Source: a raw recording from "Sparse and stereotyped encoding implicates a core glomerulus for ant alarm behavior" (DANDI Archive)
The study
The authors image odour-evoked calcium responses in the antennal lobe, the brain's first smell centre, of living clonal raider ants (Ooceraea biroi). They ask how alarm pheromones are represented across glomeruli and how alike this is between individuals.

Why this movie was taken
It is one of many recordings in the unilateral alarm pheromone set; others use other pheromones, concentrations or ants, and the archive also holds general odorants and a paraffin oil control. Here a worker 97-104 days into adulthood gets 3% 4-methyl-3-hexanol from 2.3 to 7.3 s. Olfactory sensory neurons express GCaMP6s (ObirOrco-QF2, 15xQUAS-GCaMP6s), brighter when calcium rises. Right antennal lobe, two-photon; up is lateral, right is anterior (picture may be rotated or mirrored). Left panel: fluorescence, dim planes brightened. Right panel: largest dF/F among planes against the first two volumes, black 0% or less to white +202%; falls are not shown, and movement or depth drift can cause speckle or bright edges. Maximum projection of 8 of 33 planes (35-140 µm deep), sideways movement corrected per plane. 40 frames, about 1.2 s apart, 0-47.18 s; 0.385 µm per pixel. Not chosen for what it shows; it may be uneventful.

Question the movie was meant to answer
Does fluorescence in the antennal lobe change around the odour pulse, and if so where, when and for how long?

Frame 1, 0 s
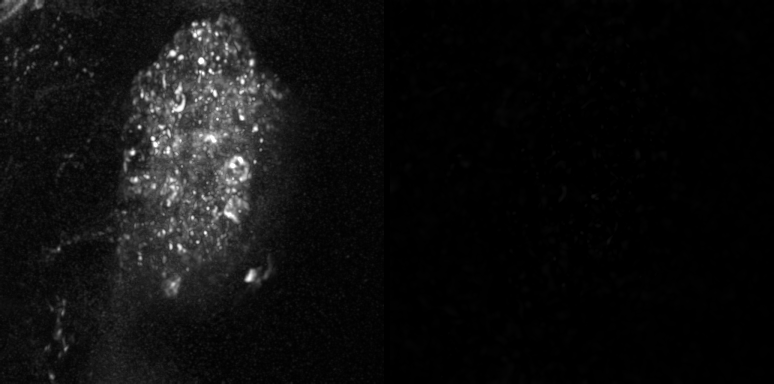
The right antennal lobe of this worker is at rest, about two seconds before the alarm odour arrives. Odorants bind receptors on olfactory sensory neurons in the antenna. Each receptor pairs with the co-receptor Orco to form a cation channel, so binding depolarises the neuron and sends spikes down its axon. The axons end in glomeruli, of which this ant has roughly 500; in insects generally, neurons sharing a receptor converge on the same one. There, spikes open calcium channels in the terminals, driving transmitter release onto projection neurons and local interneurons. Only the Orco-expressing sensory neurons carry GCaMP6s, so the signal reports input to the lobe, not its output.

At rest, the sensory axons fill an elongated lobe with diffuse neuropil, fine puncta and a few rounded, rim-bright profiles near the anterior side that are probably single glomeruli. The brightest puncta may be dense terminals or accumulated indicator, so brightness alone does not mean activity. The dF/F map is almost black, which is partly built in because this volume belongs to its own baseline, but it gives a clean reference. The test is whether 4-methyl-3-hexanol recruits a few glomeruli or many, and for how long.

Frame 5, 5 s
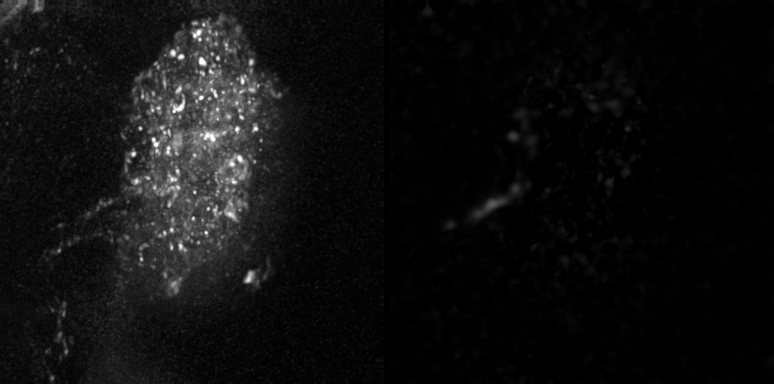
About two and a half seconds into the odour, the lobe shows no broad rise in sensory input, but a local change has begun outside it. A thin strand beside the lobe's posterior edge, hardly visible before the pulse, appears about a second after onset and is now more than four times its resting brightness; it probably consists of Orco-expressing axons. A weaker, diffuse patch on the same edge brightens with it and could be one or a few glomeruli receiving input.

A calcium rise in those fibres fits best, because a second fine filament running about 13 µm away keeps its brightness and position while the strand lights up. Movement is not excluded: the rim-bright anterior profile softens and dims over the same interval and speckle spreads across the lobe, so the tissue has probably shifted slightly in depth. Whether the odour, the switching airstream or spontaneous activity drives the strand cannot be told from its timing alone. Most of the neuropil and its puncta keep their earlier brightness, which argues against massive recruitment in these planes. Decay after the odour ends would favour calcium; persistence would favour displacement.

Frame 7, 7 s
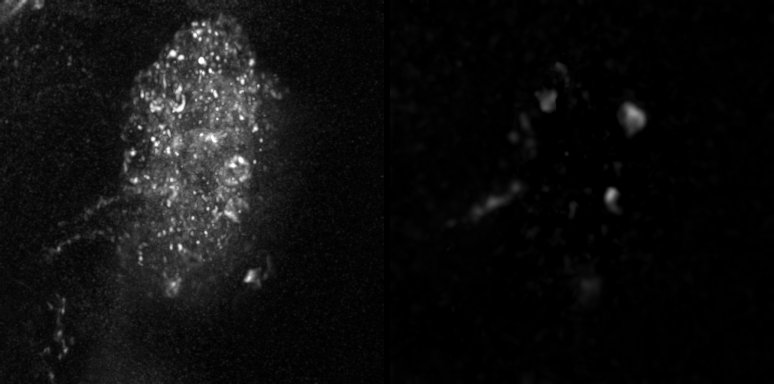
The alarm odour now drives sensory input into a small set of glomeruli. Between 6 and 7 s, a compact glomerulus-sized patch near the lobe's anterior edge rises from almost nothing to become the strongest signal. A smaller crescent further medial on that side and a patch in the posterolateral lobe, both barely detectable at 6 s, strengthen with it; a faint medial patch may be another. Filled, separate domains rising together fit calcium entering converging axon terminals better than displacement, especially as the anterior rim-bright profile has sharpened again and the speckle has subsided.

Input arrives four to five seconds after nominal odour onset, too late for transduction or GCaMP6s kinetics alone, so odour probably reached the antenna late. In published recordings from this species, responses are likewise not usually seen in the first five volumes (PMC11265976). Most neuropil stays dark in the map, indicating sparse recruitment in these planes.

The posterior strand rose earlier and fades only slightly as the lobe regains its resting appearance. Displacement should have reversed with the lobe, so calcium in those fibres looks likelier, though its earlier start sets it apart from the glomerular response.

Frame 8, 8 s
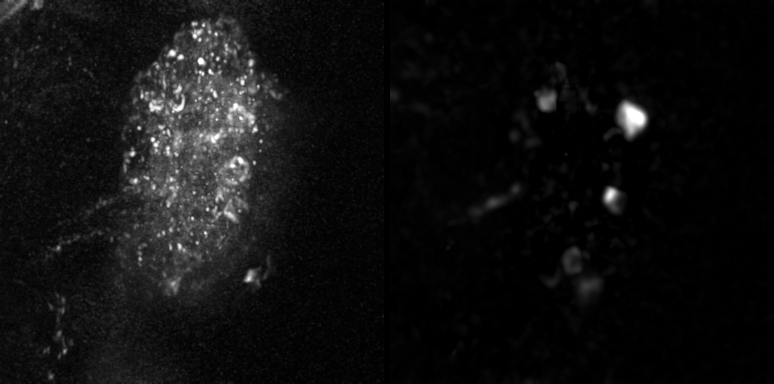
Sensory input to the recruited glomeruli is still climbing about a second after the nominal end of the odour. The anterior glomerulus rises about two and a half fold, with its core reaching the map's +202% ceiling, and it now stands out in the raw fluorescence. The anteromedial crescent nearly doubles and fills towards a rounded, lopsided domain, and the posterolateral glomerulus gains by about half. This continued rise supports late odour delivery, though slow GCaMP6s kinetics and calcium still entering the terminals probably contribute.

Another glomerulus joins near the medial end: a faint ring, absent at 7 s, beside the weak medial patch, which also brightens. Its ring form suggests calcium in terminals near the glomerular rim, where sensory axons end in honeybees (PMC4148592). Its lag could reflect weaker receptor sensitivity, so that it becomes detectable later. Response strength thus differs sharply between glomeruli, and most of the imaged lobe remains unrecruited. The posterior strand fades as these rise, which again separates it from the odour response.

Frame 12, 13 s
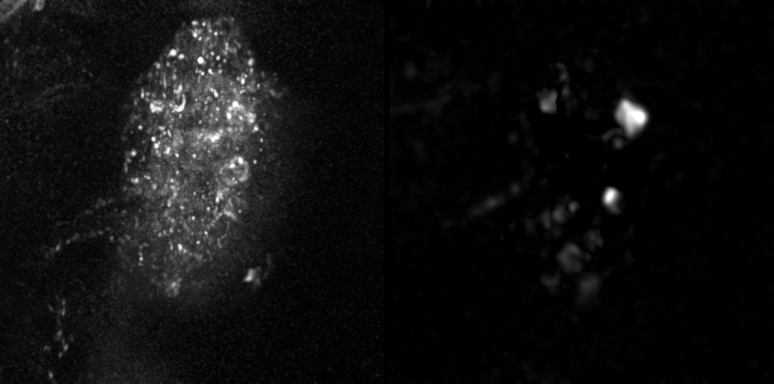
The recruited glomeruli have passed their peak, and their sensory input is already easing six seconds after the nominal end of the odour. The anterior glomerulus has its largest saturated core at about 10 s, which then shrinks to roughly a quarter of that extent by 13 s, so the map's ceiling hides its exact peak. The anteromedial glomerulus peaks a little later, at about 11 to 12 s, and stays strong, with a small part of it also clipped. The posterolateral glomerulus loses about a third of its peak. The medial ring fills in by about 10 s and then weakens, consistent with weak recruitment.

GCaMP6s alone would probably have decayed further by now, so receptor neurons are probably still firing, either because odour lingers at the antenna or because their receptors stay active. Slow calcium clearance from the terminals could add to this.

A faint mottled patch beside the medial ring and a small arc and spot just medial to the anterior glomerulus appear by 10 to 11 s; they may be weakly driven glomeruli. Further specks appear in the central lobe at 12 to 13 s, from weak late input or slight movement. The posterior strand keeps fading gradually, as a decaying calcium signal would. Input remains sparse.

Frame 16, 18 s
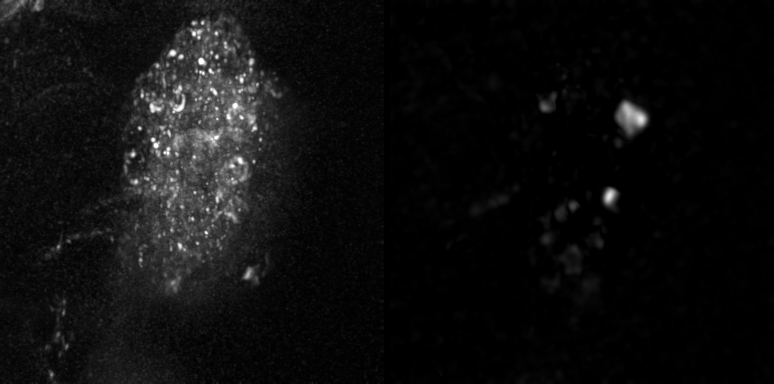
The sensory input is subsiding slowly, and the main responders are decaying in place. The anterior glomerulus loses its saturated core by about 17 s and dims further by 18 s, yet keeps its outline, as expected if calcium is being cleared from fixed terminals. Its anterior part stays brightest, with a faint seam beside it, so this patch may hold two neighbouring glomeruli or two unevenly driven groups of terminals. The anteromedial glomerulus falls less and remains strong. The posterolateral glomerulus and the weak medial ones fade towards background.

Nearly 11 s after the nominal odour end, calcium is still well above baseline in the strongest responders. That is longer than GCaMP6s decay alone should give, so lingering odour or sustained receptor firing still seems likely.

The central specks hold their positions and then dim, so weak late input is at least as plausible for them as movement. The posterior strand fades smoothly too, while the filament beside it does not change. That pattern favours clearance of calcium from the strand's fibres over displacement.

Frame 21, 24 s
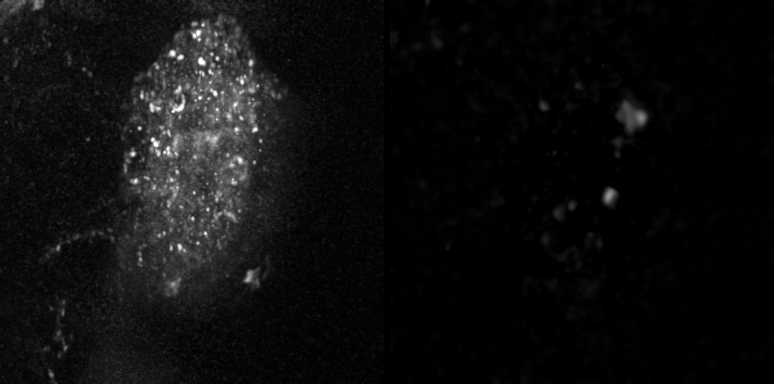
The sensory terminals are still clearing calcium, and input to the recruited glomeruli is fading without any sign of a second response. The anterior glomerulus loses roughly half its remaining signal, gradually at first and with a clear step down between 23 and 24 s. Its broad posterior part dims more, leaving a rounded anterior domain that strengthens the case for two neighbouring glomeruli, or two terminal groups with different drive or clearance. The anteromedial glomerulus loses only about a third and now roughly matches it. The posterolateral one is almost at background.

The central and medial patches fade unevenly, flickering but holding their places, which fits weak input plus slight movement. The faint patch just medial to the anterior glomerulus, present since about 10 s, changes shape from 19 s, stretching medially; that change, unlike its earlier appearance, is probably tissue shift. The lobe as a whole has dimmed by about a tenth since the start, through bleaching or slow depth drift, so the decay rates are approximate.

The posterior strand has almost vanished after a smooth decline of some 20 s, as calcium clearance would give. Nearly 17 s after the nominal odour end, only the strongest responders stay clearly elevated, probably through lingering odour or receptor firing that outlasts it.

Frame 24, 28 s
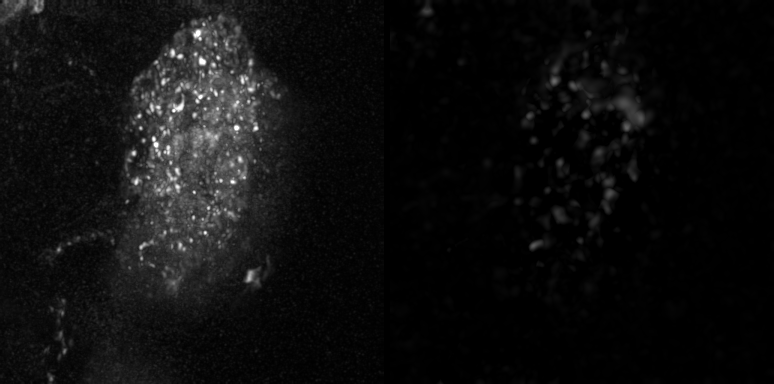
The odour response is still running down, but the lobe has probably shifted or deformed, so calcium and movement are now hard to separate. From 25 s, and strongly by 28 s, small flecks spread across most of the lobe in the map. They match individual puncta rather than filling glomerulus-sized domains, and in the raw fluorescence many puncta rearrange at once. Broad new sensory input more than 20 s after the odour would be expected to fill whole glomeruli, so movement explains the flecks better.

The anteromedial glomerulus keeps its place and dims steadily, which fits continuing calcium clearance. The anterior glomerulus also dims, but it blurs posterolaterally into a diffuse band by 27 to 28 s. That band could be resting neuropil moved into the planes, although weak late input cannot be excluded, and the split into two domains can no longer be judged. The posterior strand does not return with this shift, which again argues against displacement as its cause.

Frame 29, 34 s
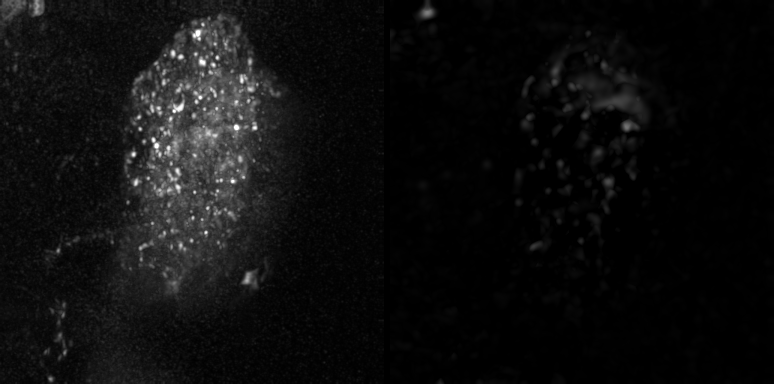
The odour-driven input has nearly run down, and what remains is increasingly shaped by a shift of the lobe that holds for several volumes. The anterior glomerulus itself keeps dimming at 29 s while the smooth band behind it brightens; by 34 s it is part of a weak band stretching posteriorly. Residual calcium in its terminals probably still contributes, but a stretched band with a sharp medial border looks less like one glomerulus than displaced neuropil.

The flecks weaken at 30 s and then return in nearly the same places, and thin arcs now trace the lobe's lateral outline. Signal also builds in tissue well outside the lobe. Such edge-following signal, returning flecks and a change shared with distant tissue fit a displaced lobe with small wobbles better than renewed firing. The compact spot just medial to the anterior glomerulus outlasts it, but lies beside bright puncta in the raw fluorescence, so displacement again seems likelier than late recruitment. The anteromedial glomerulus no longer stands out as a filled domain. No new glomerulus-sized response appears, so sensory input stays sparse and single-phased.

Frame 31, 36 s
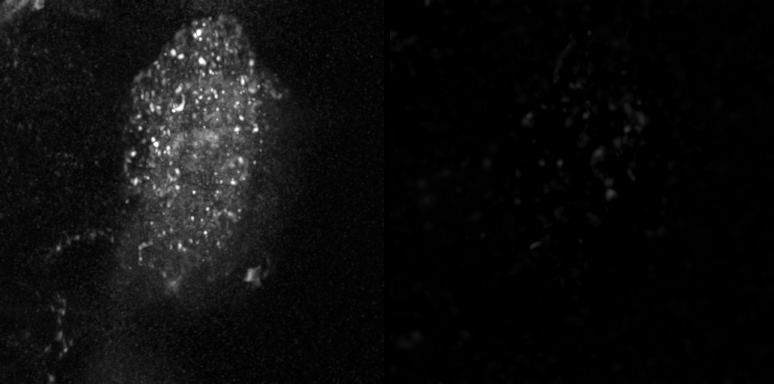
The lobe has moved part of the way back, and with most of the displacement gone, little odour-driven sensory input can be detected. The smooth anterior band vanishes between 34 and 35 s, together with a bright spot in tissue well outside the lobe. Calcium clearance through GCaMP6s should fade over several volumes, as the main responders did earlier, so a loss this abrupt and shared with distant tissue points to movement. The flecks outlast the band, some brightening at 35 s, then mostly fade by 36 s; different depths probably resettled at slightly different times. The puncta now resemble their arrangement just before the shift more closely than that at the start, and the rim-bright anterior profile stays much fainter than at rest, so a slow drift or bleaching remains underneath.

Neither the anterior nor the anteromedial glomerulus now stands out as a filled domain. Their terminals have probably returned close to resting calcium about 29 s after the nominal odour end, although the weak flecks on the anterior side and the dimmer lobe could hide a small residue.

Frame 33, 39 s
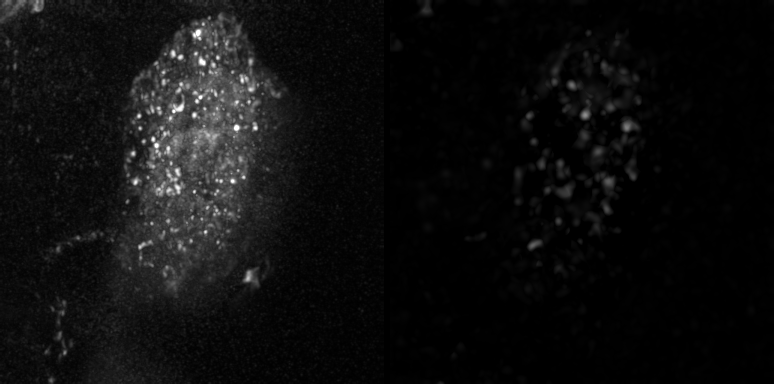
The lobe has probably been displaced again, and its sensory axons show no convincing new odour input. At 38 s the smooth anterior band reappears within a single volume, together with the lateral outline arc and the bright spot in tissue well outside the lobe. By 39 s the band has mostly faded, while flecks strengthen across the lobe, many where weak ones already lay at 36 s. Widespread firing should fill glomeruli, but these flecks remain the size of single puncta, and puncta in the raw fluorescence change their relative brightness.

The band's return with signal in distant tissue supports my earlier reading of displaced neuropil. Because it again changes before most flecks, different depths probably move at slightly different times. The repeated shift suggests intermittent body movement, perhaps muscle or gut contraction, rather than steady drift. The anterior and anteromedial glomeruli do not re-emerge as compact filled domains, so the odour response still appears single-phased, though small residual calcium could be masked.

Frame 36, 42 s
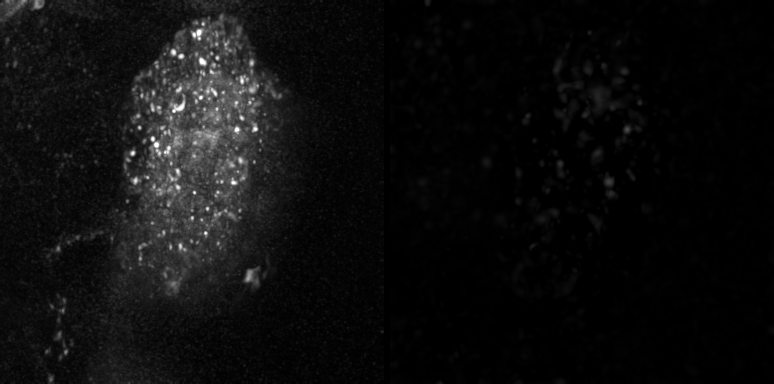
The lobe is probably settling back towards its resting position a second time, and its sensory axons show no sustained new odour input. The flecks fade in place over about three volumes, and the signal in tissue well outside the lobe is lost by 41 s. A gradual fade could also be calcium clearing from terminals, but the flecks remain punctum-sized and fade across the lobe along with the distant signal, so relaxing displacement fits better.

A smooth patch with a sharp medial border flashes up on the anterolateral side at 40 s, is almost gone at 41 s, and a weaker, differently shaped one is present at 42 s. Such a rapid loss is hard to reconcile with the slow decay of the main responders, so neuropil wobbling through the planes is likelier than repeated firing. Faint curved outlines at the medial end at 42 s are too weak to call recruitment. Some 35 s after the nominal odour end, the main responding glomeruli are probably near resting calcium.

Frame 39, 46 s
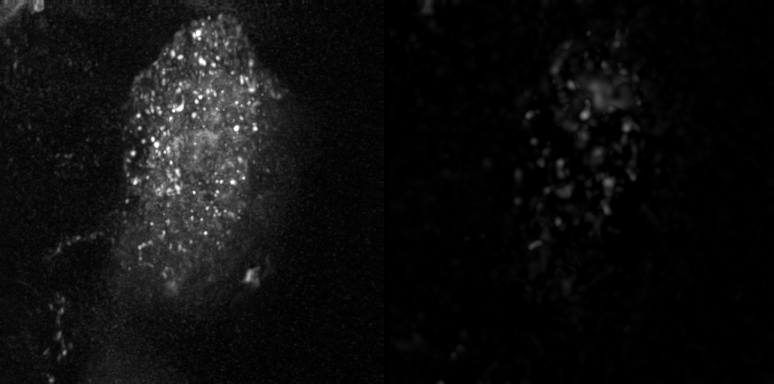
The lobe is probably being displaced a third time, and its sensory axons still show no convincing second response to the alarm odour. The settling I described at 42 s was brief: punctum-sized flecks strengthen from 44 to 46 s, mostly where weak ones already lay. The posterolateral outline arc returns with them, and by 46 s so does the signal in tissue far outside the lobe. This is the same combination as in the earlier shifts, which supports intermittent body movement.

The anterolateral smooth patch changes little until 45 s, then brightens and spreads anteriorly by 46 s into a hooked, irregular shape. Late firing or spontaneous input cannot be excluded there, but its shape and timing fit displaced neuropil better than a refilled glomerulus.

The secure response therefore remains sparse and single-phased: a few glomeruli rose from about 6 to 7 s, peaked by roughly 10 s and decayed over some 15 to 20 s, with their final return to rest partly hidden by movement.

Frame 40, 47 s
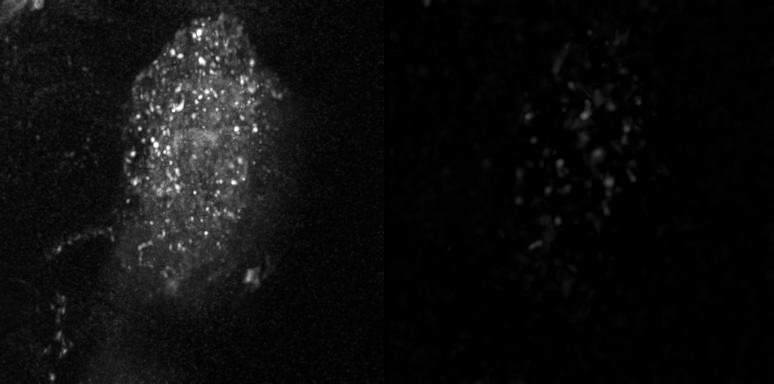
The lobe is probably relaxing from its third displacement as the recording ends, with no second wave of sensory input. The hooked anterolateral patch collapses within one volume to a few weak spots, while the signal in distant tissue vanishes and the lateral outline arc weakens. GCaMP6s normally decays more slowly than that, and the main responders took 15 to 20 s, so this loss weakens the late-firing alternative I left open at 46 s. Most punctum-sized flecks stay in place and dim less, as at 35 s, when smooth neuropil also recovered before the flecks. The lobe has not regained its resting state: its puncta are still arranged more as at 28 and 39 s than as at the start, and the whole lobe is about an eighth dimmer, through bleaching, depth drift or both.

With the patch gone, neither the anterior nor the anteromedial glomerulus stands out as a filled domain. Their terminals are probably near resting calcium 40 s after the nominal odour end, although the remaining flecks, the residual displacement and the dimmer lobe could hide a small residue.

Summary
Odour receptors paired with Orco depolarise antennal sensory neurons, whose spikes open calcium channels in axon terminals within glomeruli. GCaMP6s here reports that input, not the lobe's output. The lobe was quiet at 0 s. Between 6 and 7 s, 4-methyl-3-hexanol drove a strong anterior glomerulus, an anteromedial one and a weaker posterolateral one. By 8 s a faint medial ring and a neighbouring patch had joined, while most imaged neuropil stayed dark. The strongest terminals peaked at about 10 to 12 s, well after the nominal odour end, then cleared calcium over 15 to 20 s, the anteromedial glomerulus more slowly. Sparse input fits published work, in which only a small fraction of the roughly 500 glomeruli respond to alarm pheromones (PMC11265976).

From about 25 s, punctum-sized flecks spread across the lobe and fluctuated to the end, probably because intermittent body movement shifted its depth. At 47 s the lobe was still displaced and about an eighth dimmer than at 0 s. No convincing second response appeared.

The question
Yes: fluorescence rises around the pulse, but the movie answers only partly. Where is clear in these planes: two strong glomeruli on the anterior side, one weaker posterolateral one, and two faint medial ones, best seen at 7, 8 and 13 s. All five responded again in another recording of the same odour in this ant; the still fainter mottled, central and anterior spots did not clearly do so. Onset is clear at 6 to 7 s, 4 to 5 s after nominal odour onset, and was the same in that recording. Duration is less certain: the strongest responders remain elevated at 24 s, but by 28 s movement mixes with their decay, so return to rest cannot be timed. The clipped peaks, hidden falls, slow dimming of the lobe, 25 omitted planes and lack of a paraffin oil trial also limit the answer.

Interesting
1. Elevated calcium outlasts the nominal pulse by more than 15 s. Receptor neurons may keep firing, or odour may linger or arrive late. Prolonged calcium after odour offset is also known in fly sensory axons (PMC5960692). I am confident it persists but unsure why. Measuring odour at the antenna with a photoionisation detector while recording sensilla would separate these.

2. The anteromedial glomerulus decays more slowly than the anterior one, which may itself contain two domains. The same order held in the second recording of this ant. Receptor types could differ in sensitivity or adaptation, or terminals in calcium clearance. Confidence is moderate, because clipping and movement affect the comparison. Repeated trials across concentrations, imaged faster and unclipped, with anatomical labelling of glomerular borders, would test it.

3. The posterior strand brightens more than fourfold, two to three seconds before the glomeruli, and fades smoothly by about 24 s while a parallel filament stays constant. A calcium rise in a few fibres is therefore likelier than movement. It was absent in the second recording with the same odour, so it may be spontaneous or driven by something other than the odour; confidence is moderate that it is calcium, low for its cause. Paraffin oil trials with a calcium-insensitive red marker in the same axons would test both.

